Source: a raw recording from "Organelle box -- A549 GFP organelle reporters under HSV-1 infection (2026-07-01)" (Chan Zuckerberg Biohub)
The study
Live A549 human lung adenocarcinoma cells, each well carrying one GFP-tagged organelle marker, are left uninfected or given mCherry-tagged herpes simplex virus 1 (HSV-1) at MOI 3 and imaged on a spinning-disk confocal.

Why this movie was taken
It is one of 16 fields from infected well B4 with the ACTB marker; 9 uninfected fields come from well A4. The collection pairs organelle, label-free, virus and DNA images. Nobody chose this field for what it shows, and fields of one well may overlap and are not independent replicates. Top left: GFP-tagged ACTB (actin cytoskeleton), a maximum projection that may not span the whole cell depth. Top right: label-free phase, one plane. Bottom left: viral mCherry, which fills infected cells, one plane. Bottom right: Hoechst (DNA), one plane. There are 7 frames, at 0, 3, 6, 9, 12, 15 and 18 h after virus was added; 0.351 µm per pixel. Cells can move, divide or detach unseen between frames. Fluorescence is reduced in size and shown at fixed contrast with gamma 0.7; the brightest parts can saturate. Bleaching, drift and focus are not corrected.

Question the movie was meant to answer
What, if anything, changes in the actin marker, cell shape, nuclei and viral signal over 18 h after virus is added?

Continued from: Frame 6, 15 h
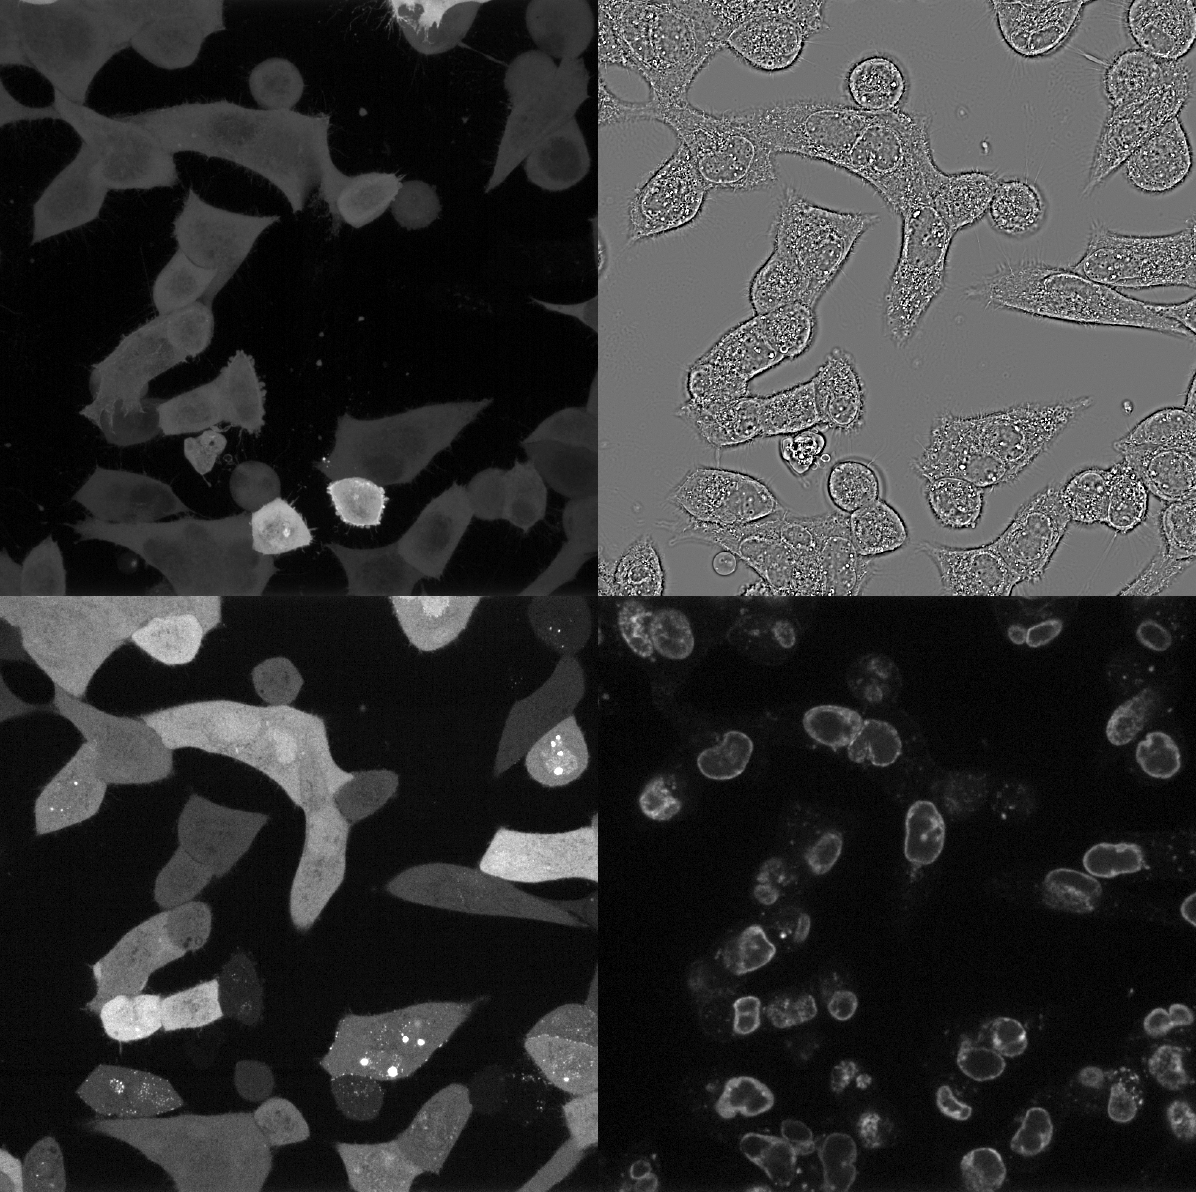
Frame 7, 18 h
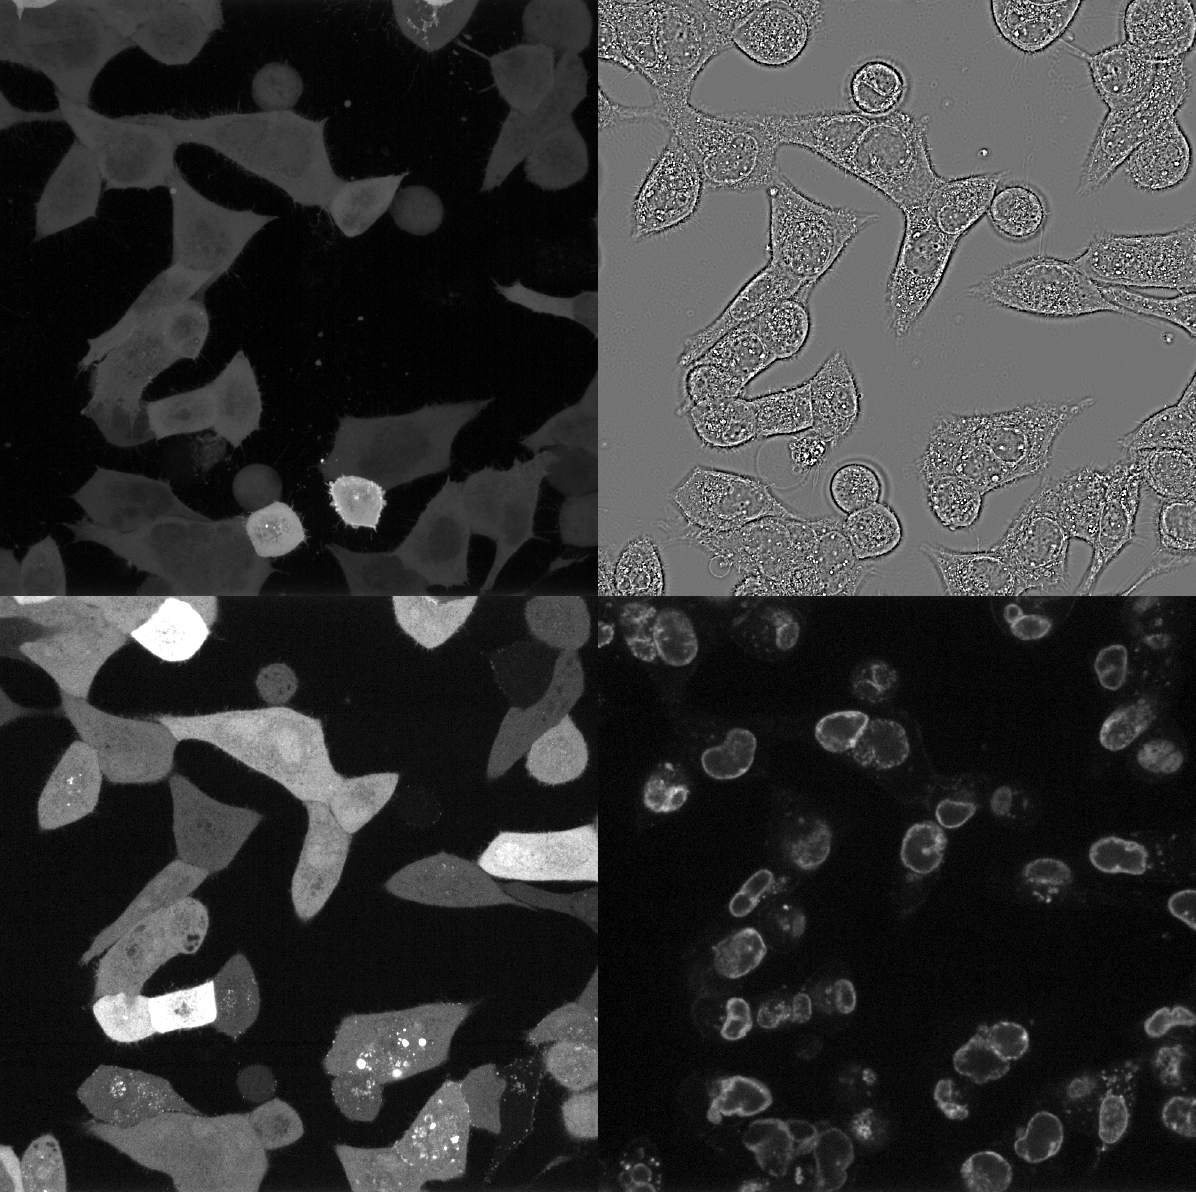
Late-starting cells keep catching up in viral gene expression, and a few contracted cells are still spreading. The small cell beside the long body has tripled its mCherry to nearly match it and has spread to a point, yet keeps its higher ACTB-GFP, so it probably caught up by its own expression rather than fusing. In the central-left cluster, a compact cell has stretched into a spindle, and a round pair at lower right has flattened. These are individual recoveries: the cells together cover about the same area as at 12 h, far from the original sheet, whereas uninfected fields are by now nearly confluent.

The spread cell beside that pair has gained many bright foci over its nucleus, probably viral protein accumulating. Puncta outline some nearly negative cells and could be virus particles at their surface. The upper-right round cell has lost its foci, but its nuclear rim is also blurred, so focus may explain this.

The fragmented cell has swollen a clear bubble and lost most ACTB-GFP, suggesting membrane rupture. The ACTB-rich cell at the upper margin has largely left view, leaving only branched ACTB strands, probably a trail of its retraction. Elsewhere ACTB persists, though dimmer: over 18 h, typical ACTB-GFP within cells falls by about 30%, against 7–20% in uninfected fields, so bleaching explains only part of it. Cell shape still varies independently of viral expression.

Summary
A549 cells hold their shape by balancing cortical actomyosin tension against adhesion, while HSV-1 replicates in the nucleus. At 0 h the cells form a patchy, mostly spread sheet with textured chromatin and no detectable mCherry. By 3 h some have contracted or blebbed, and by 6 h the sheet has largely separated into spindles and spheres with retraction fibres; covered area falls from about 88% of the field to 72% at 6 h and under 60% from 12 h. Uninfected fields do the opposite, filling in to near confluence and continuing to divide. Viral expression is first detectable at 6 h, most clearly in one round cell whose Hoechst has become a rim. It spreads by 9 h and is widespread but very uneven by 15–18 h, probably because genome dose and the onset of expression vary. Nuclear interiors darken and DNA moves to the margin from 6 h onward, commonly by 15 h, consistent with replication compartments displacing chromatin, as described in other cells (PMC6832731). From 12 h several round cells spread again while mCherry rises, so their actin system still works, but others contract and the field regains no area. ACTB-GFP persists in most cells at a lower level; one fragmented cell lost most of it by 18 h, probably through membrane rupture.

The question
The movie and the uninfected fields answer most of this. The rise in viral signal (background at 0 h, first at 6 h, strong by 15–18 h) and the nuclear change from textured chromatin to rims (0 h against 9–18 h) are clear, and neither occurs in uninfected cells. Cell shape also changes clearly: contraction at 3–9 h, then re-spreading of individual cells without net recovery at 12–18 h. Two other fields of the infected well contract on the same schedule and three uninfected fields do not, so imaging alone is not the cause. ACTB is redistributed with shape, into blebs, spiky margins, retraction fibres and compact bodies, but no consistent actin structure accompanies viral expression. Typical ACTB-GFP within cells falls by about 30% here, and by 28–39% in the other two infected fields, against 7–20% in uninfected ones. Some loss is therefore probably tied to infection; host shutoff, in which viral vhs cleaves host mRNAs (PMC7925104), is one possible reason, but cell shape and focus also affect brightness. Contraction precedes detectable mCherry and does not track it cell by cell, so early infection and the inoculum itself remain possible causes. All infected fields come from one well and all controls from another.

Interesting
1. Several cells re-spread as mCherry rose (9–18 h), while total covered area stayed flat. They may be recovering from inoculation stress or from an early, reversible viral effect. I am fairly sure of the re-spreading but unsure of the cause. Mock and UV-inactivated inocula, with single-cell tracking of area and mCherry, would separate these.

2. Cells show different reporter patterns: some have very bright diffuse mCherry with few foci, others dimmer mCherry with many large foci over the nucleus (15–18 h). These could be different stages or outcomes of infection, or protein aggregates; fluorescent tags on the capsid protein VP26 can aggregate in nuclei (PMC3432071), but the tagged protein is not stated here. The difference is clear; its meaning is a guess. Z-stacks with ICP8, capsid and lysosome staining would locate the foci, and frequent imaging would show whether one pattern becomes the other.

3. Two bodies may be syncytia: the long body (two nuclei from 9 h) and a broad body at the lower left margin (at least three nuclear profiles from 12 h), each evenly filled with mCherry where neighbouring cells had differed. Most other contacts keep sharp mCherry steps, so fusion is not general. Confidence is low to moderate; a membrane marker and imaging every few minutes would test it.

4. Puncta outline a few nearly negative cells at 18 h. They could be progeny virus bound to cells that resist or delay expression, or just debris. Confidence is low. Envelope glycoprotein staining without permeabilisation, and blocking attachment with late-added heparin or neutralising antibody, would test this.

